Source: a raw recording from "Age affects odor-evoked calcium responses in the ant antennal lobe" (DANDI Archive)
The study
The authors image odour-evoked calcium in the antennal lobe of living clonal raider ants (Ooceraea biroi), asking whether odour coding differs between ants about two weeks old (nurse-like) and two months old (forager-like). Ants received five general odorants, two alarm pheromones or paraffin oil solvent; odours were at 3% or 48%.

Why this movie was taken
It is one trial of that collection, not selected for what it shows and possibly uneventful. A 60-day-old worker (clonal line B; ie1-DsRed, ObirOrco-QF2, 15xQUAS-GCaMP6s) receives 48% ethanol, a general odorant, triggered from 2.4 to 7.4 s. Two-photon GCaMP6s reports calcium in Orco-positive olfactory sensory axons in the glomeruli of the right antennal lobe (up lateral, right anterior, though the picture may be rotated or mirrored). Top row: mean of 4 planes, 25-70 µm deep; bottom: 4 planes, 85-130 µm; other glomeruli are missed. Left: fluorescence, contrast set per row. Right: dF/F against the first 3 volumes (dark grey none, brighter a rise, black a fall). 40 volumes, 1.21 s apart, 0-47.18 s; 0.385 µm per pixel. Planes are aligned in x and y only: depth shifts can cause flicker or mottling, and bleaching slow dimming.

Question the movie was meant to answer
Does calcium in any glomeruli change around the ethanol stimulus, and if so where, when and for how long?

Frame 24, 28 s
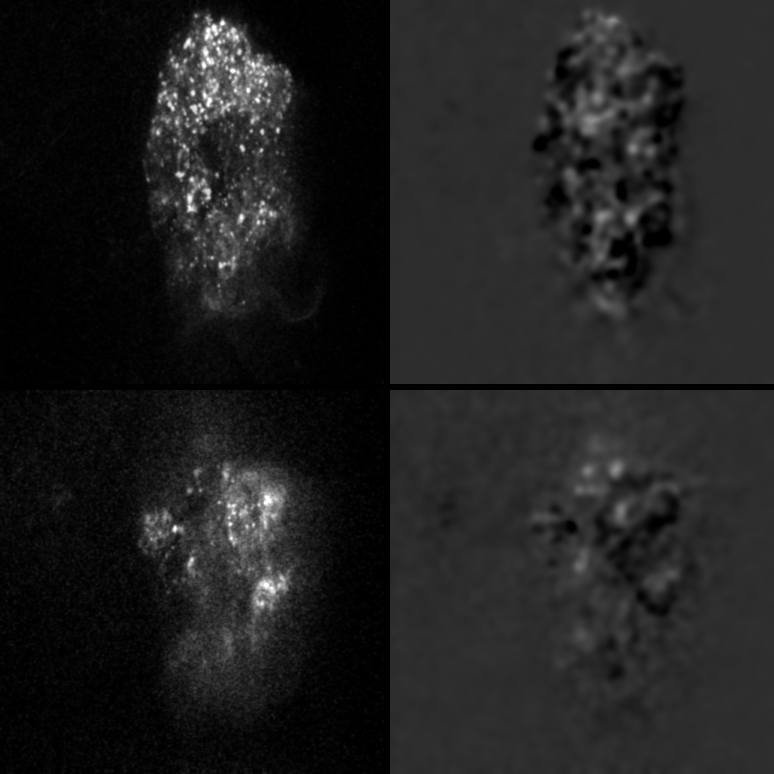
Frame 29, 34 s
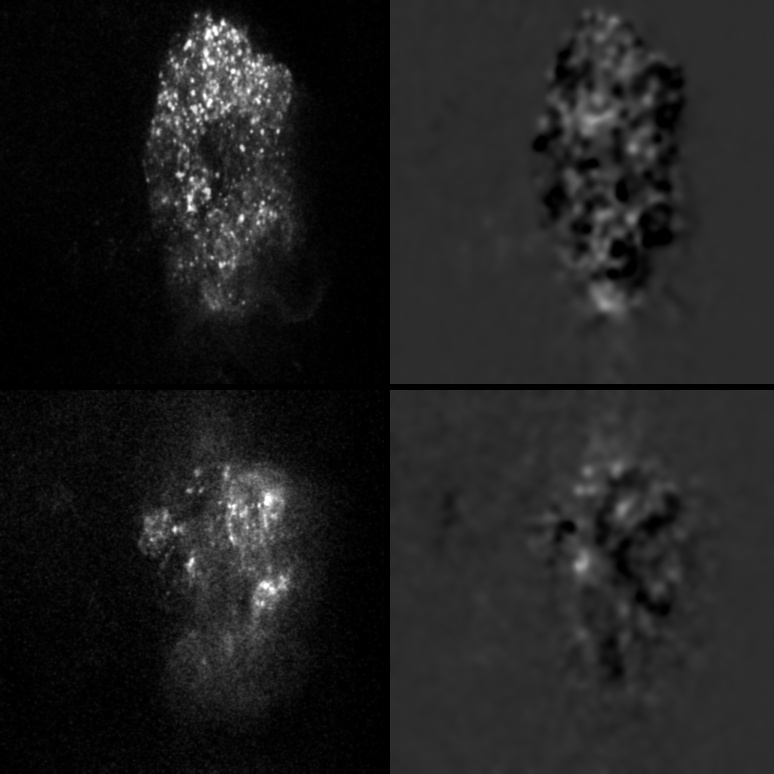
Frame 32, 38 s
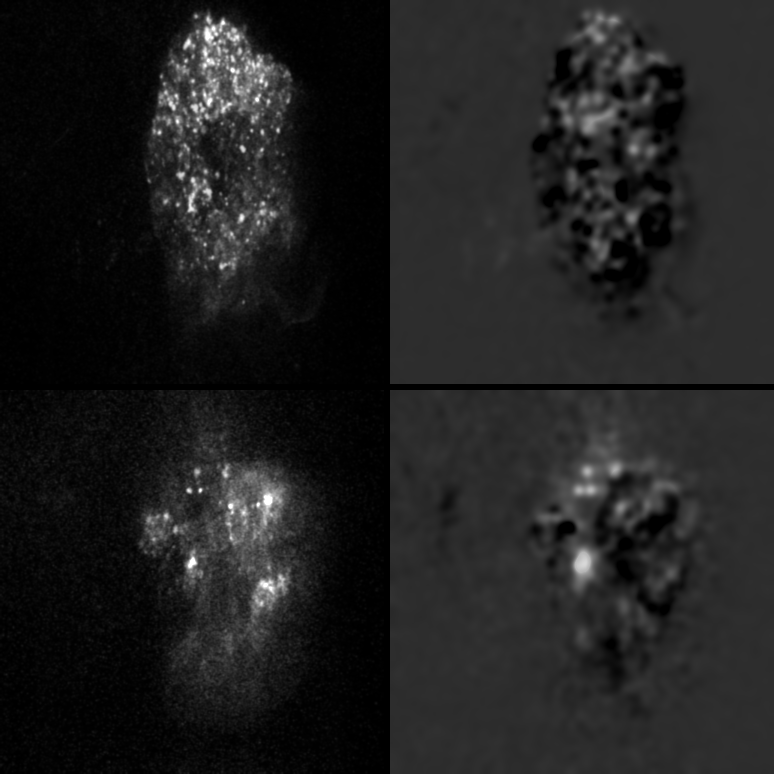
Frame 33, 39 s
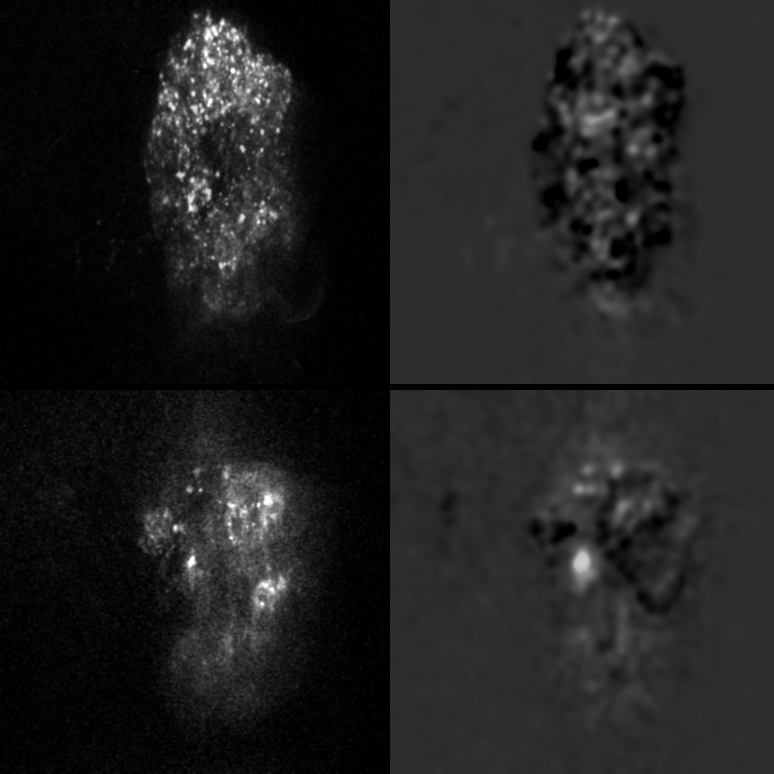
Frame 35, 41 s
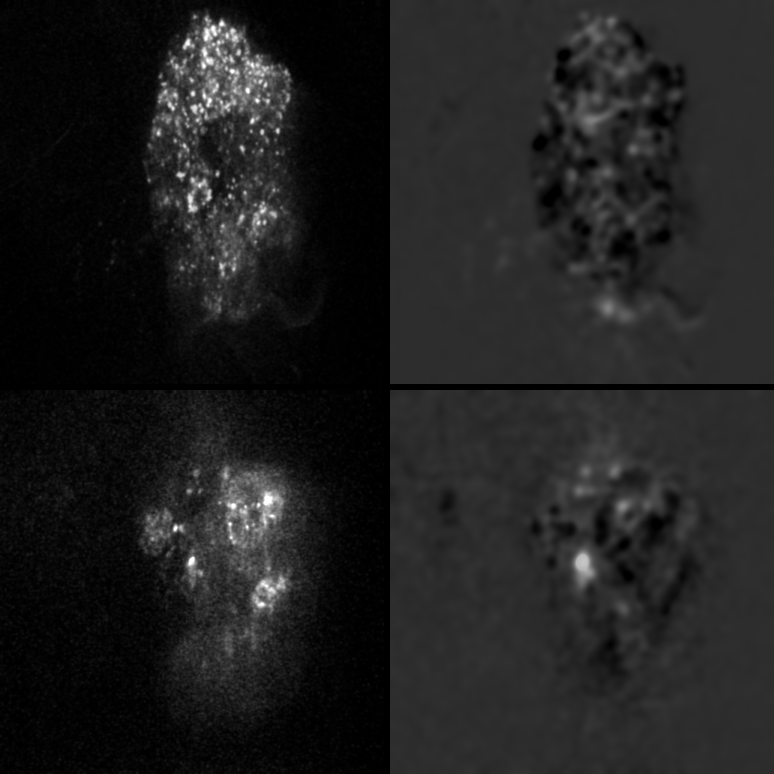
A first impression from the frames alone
A few deep sensory terminals switch on late and climb in steps to a long plateau. Seen: a small spot near baseline at 25 s brightens at 28 s, nearly doubles at 29 s, holds to 34 s, steps up again at about 35-38 s (notes: about 20, 34, 54 and nearly 70% dF/F), and is still near 50% at 47 s. Surrounding tissue hardly changes. The spot keeps most of its rise at 39 and 41 s, when nearby displacement-like signals soften. Established: GCaMP6s decays within seconds, so a plateau needs continued calcium entry, slow clearance or a lasting change of focus. Inference: steps followed by plateaus could be bursts in one receptor type, progressive recruitment of axons, a slow modulatory or delayed odour effect, or local calcium overload from light or damage. The notes report the same site also brightening in another ethanol trial of this ant but not with propionic acid, which makes a delayed ethanol-linked effect worth testing.

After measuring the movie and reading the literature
Ant smell-nerve endings light up late, stay bright
In two recordings from one two-month-old ant, a tiny string of smell-nerve endings deep in the brain brightened well after the odour ended and was still bright when recording stopped, but it began about 13 s apart after the same odour, and its cause is unknown.

The tests that would settle the cause could not be run: no solvent trial, no separate planes, no calcium-insensitive channel and no laser-power series are available. What follows is a well-measured event with an untested mechanism, clear in 2 of 3 trials of one ant and in 1 of 4 ants.

Olfactory axons usually show an odour by brightening within seconds. Here a tiny deep group of terminals, beside an isolated posterior glomerulus, fades for about 27 s, brightens over about 4 s, steps up again near 35 s and is still bright at 47 s. In the same ant's other ethanol trial several puncta along about 14 um light up nearly together at 13-15 s and stay at the display limit to the end.

Could the recording have made it? Planes are 15 um apart, averaged in fours and aligned only sideways, so a depth shift can reveal a hidden bouton. Frame matching is imperfect, and motion components fitted over the whole clip describe about 90% of each trace. But at matched focus none of 30 other puncta in the main movie and none of 34 in the sister movie match the site's rise (2.27 v at most 1.56; 4.21 v at most 1.29). Predicting from motion before onset fails there more than anywhere else, and the punctum keeps its position. I put a real local rise at about 85%. Clipping understates its size.

Is it ethanol? A fixed delay is unlikely, because identical stimuli gave onsets about 13 s apart, but with two trials a variable ethanol effect remains possible. With propionic acid the site also rises late, marginally above other puncta, so the first reader's contrast is not firm. Three other ants show no comparable rise on the same scan; one has a permanently bright body in a similar place that brightens modestly.

Intrinsic or state-dependent activity and local calcium overload from light or injury are close rivals. The spot starts dark in one trial and visible in two, but trial order is unknown, so recovery between trials is not shown.

The source paper's peak window is frames 9-14; the main event falls outside it and the sister event partly inside. The passages read mention no plateau, though plotted traces could not be seen. The nearest paper, of which only the abstract is open, reports spontaneous sensory-neuron calcium events in pupae of this species. What is left is an adult example at one site in one ant: a practical caution for scoring odour responses and a lead, not a mechanism.

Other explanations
1. Depth shift with sparse plane sampling (about 15%). For: planes 15 um apart, averaged, aligned only in x-y; spot dips in rec_16043140 at 24 and 29 s coincide with focus dips; whole-clip four-PC fits describe 90-91% of the trace in both ethanol movies; focus matches are imperfect (rec_16043140: deep 0.953-0.961, near 0.937-0.957, top 0.856-0.910, against 0.981 and 0.973 for adjacent frames). Against: the null tests (0 of 30 and 0 of 34), stable position.
2. Fixed-latency ethanol response (about 10%). For: clearest in 2 of 2 ethanol trials. Against: latencies differ by about 13 s; only two trials, so a variable-latency ethanol effect is not excluded.
3. Light, heat or injury overload (about 30%). For: one tiny site in one ant, long plateau, deep laser exposure. Against: only that surrounding tissue does not rise. The spot begins low in rec_16043140 but already visible in the other two, and trial order is unknown, so recovery between trials is not shown.
4. Bleaching, saturation, display scaling: cannot create the rise; clipping only hides its size.
5. Antennal movement, arousal or stray cue: not testable.

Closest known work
PMC13733831 (opened; abstract only): nearest. Spontaneous OSN calcium events in Ooceraea biroi pupae with GCaMP6s, lengthening by mid-metamorphosis and synchronous sawtooth events near eclosion. Same species, indicator and cells; what is left as new is only an adult example, at one deep site, lasting at least 20-30 s.
PMC5960692 (opened, passages): Drosophila ORN axons show on, off and prolonged odour responses; post-odour patterns follow offset and last seconds. Differs: onset here is 6-20 s after offset and varies.
PMC11265976 (opened, passages): source; slower decay of an evoked response in old PG_b.
PMC4208781 and PMC2324058 (not opened, search openings only): multiphoton photodamage raises endogenous fluorescence; femtosecond irradiation can trigger calcium waves in cultured cells. They make rival 3 plausible, not tested.
Hart et al. 2023: tried id not in the open collection, unchecked.

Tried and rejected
Rejected: bleaching and lobe-wide change; pure focus drift (the whole-clip PC fit is the one test that does not separate them); fixed ethanol latency.
Absent with propionic acid: not right. The top punctum falls from about 600 to 338 and rises to 842. It ranks first of its movie but barely (ratio 1.42 v off-site maximum 1.35; residual 0.35 v 0.31), matched dF/F 0.30 v 0.28 elsewhere, and it fails the >0.5 scan: marginal.
Against 'one site only': that scan also flags a small blob at (137,176) in rec_16043140 (0.77), and propionic acid gives a separate sustained rise in upper planes from about frame 9.
Against 'absent in other ants': rec_16037398 has a clipped, elongated bright body in a similar place from frame 1, whose unclipped upper end rises from 267 to about 390 and mean from 548 to about 680, below the scan threshold. Homology and cause untested.

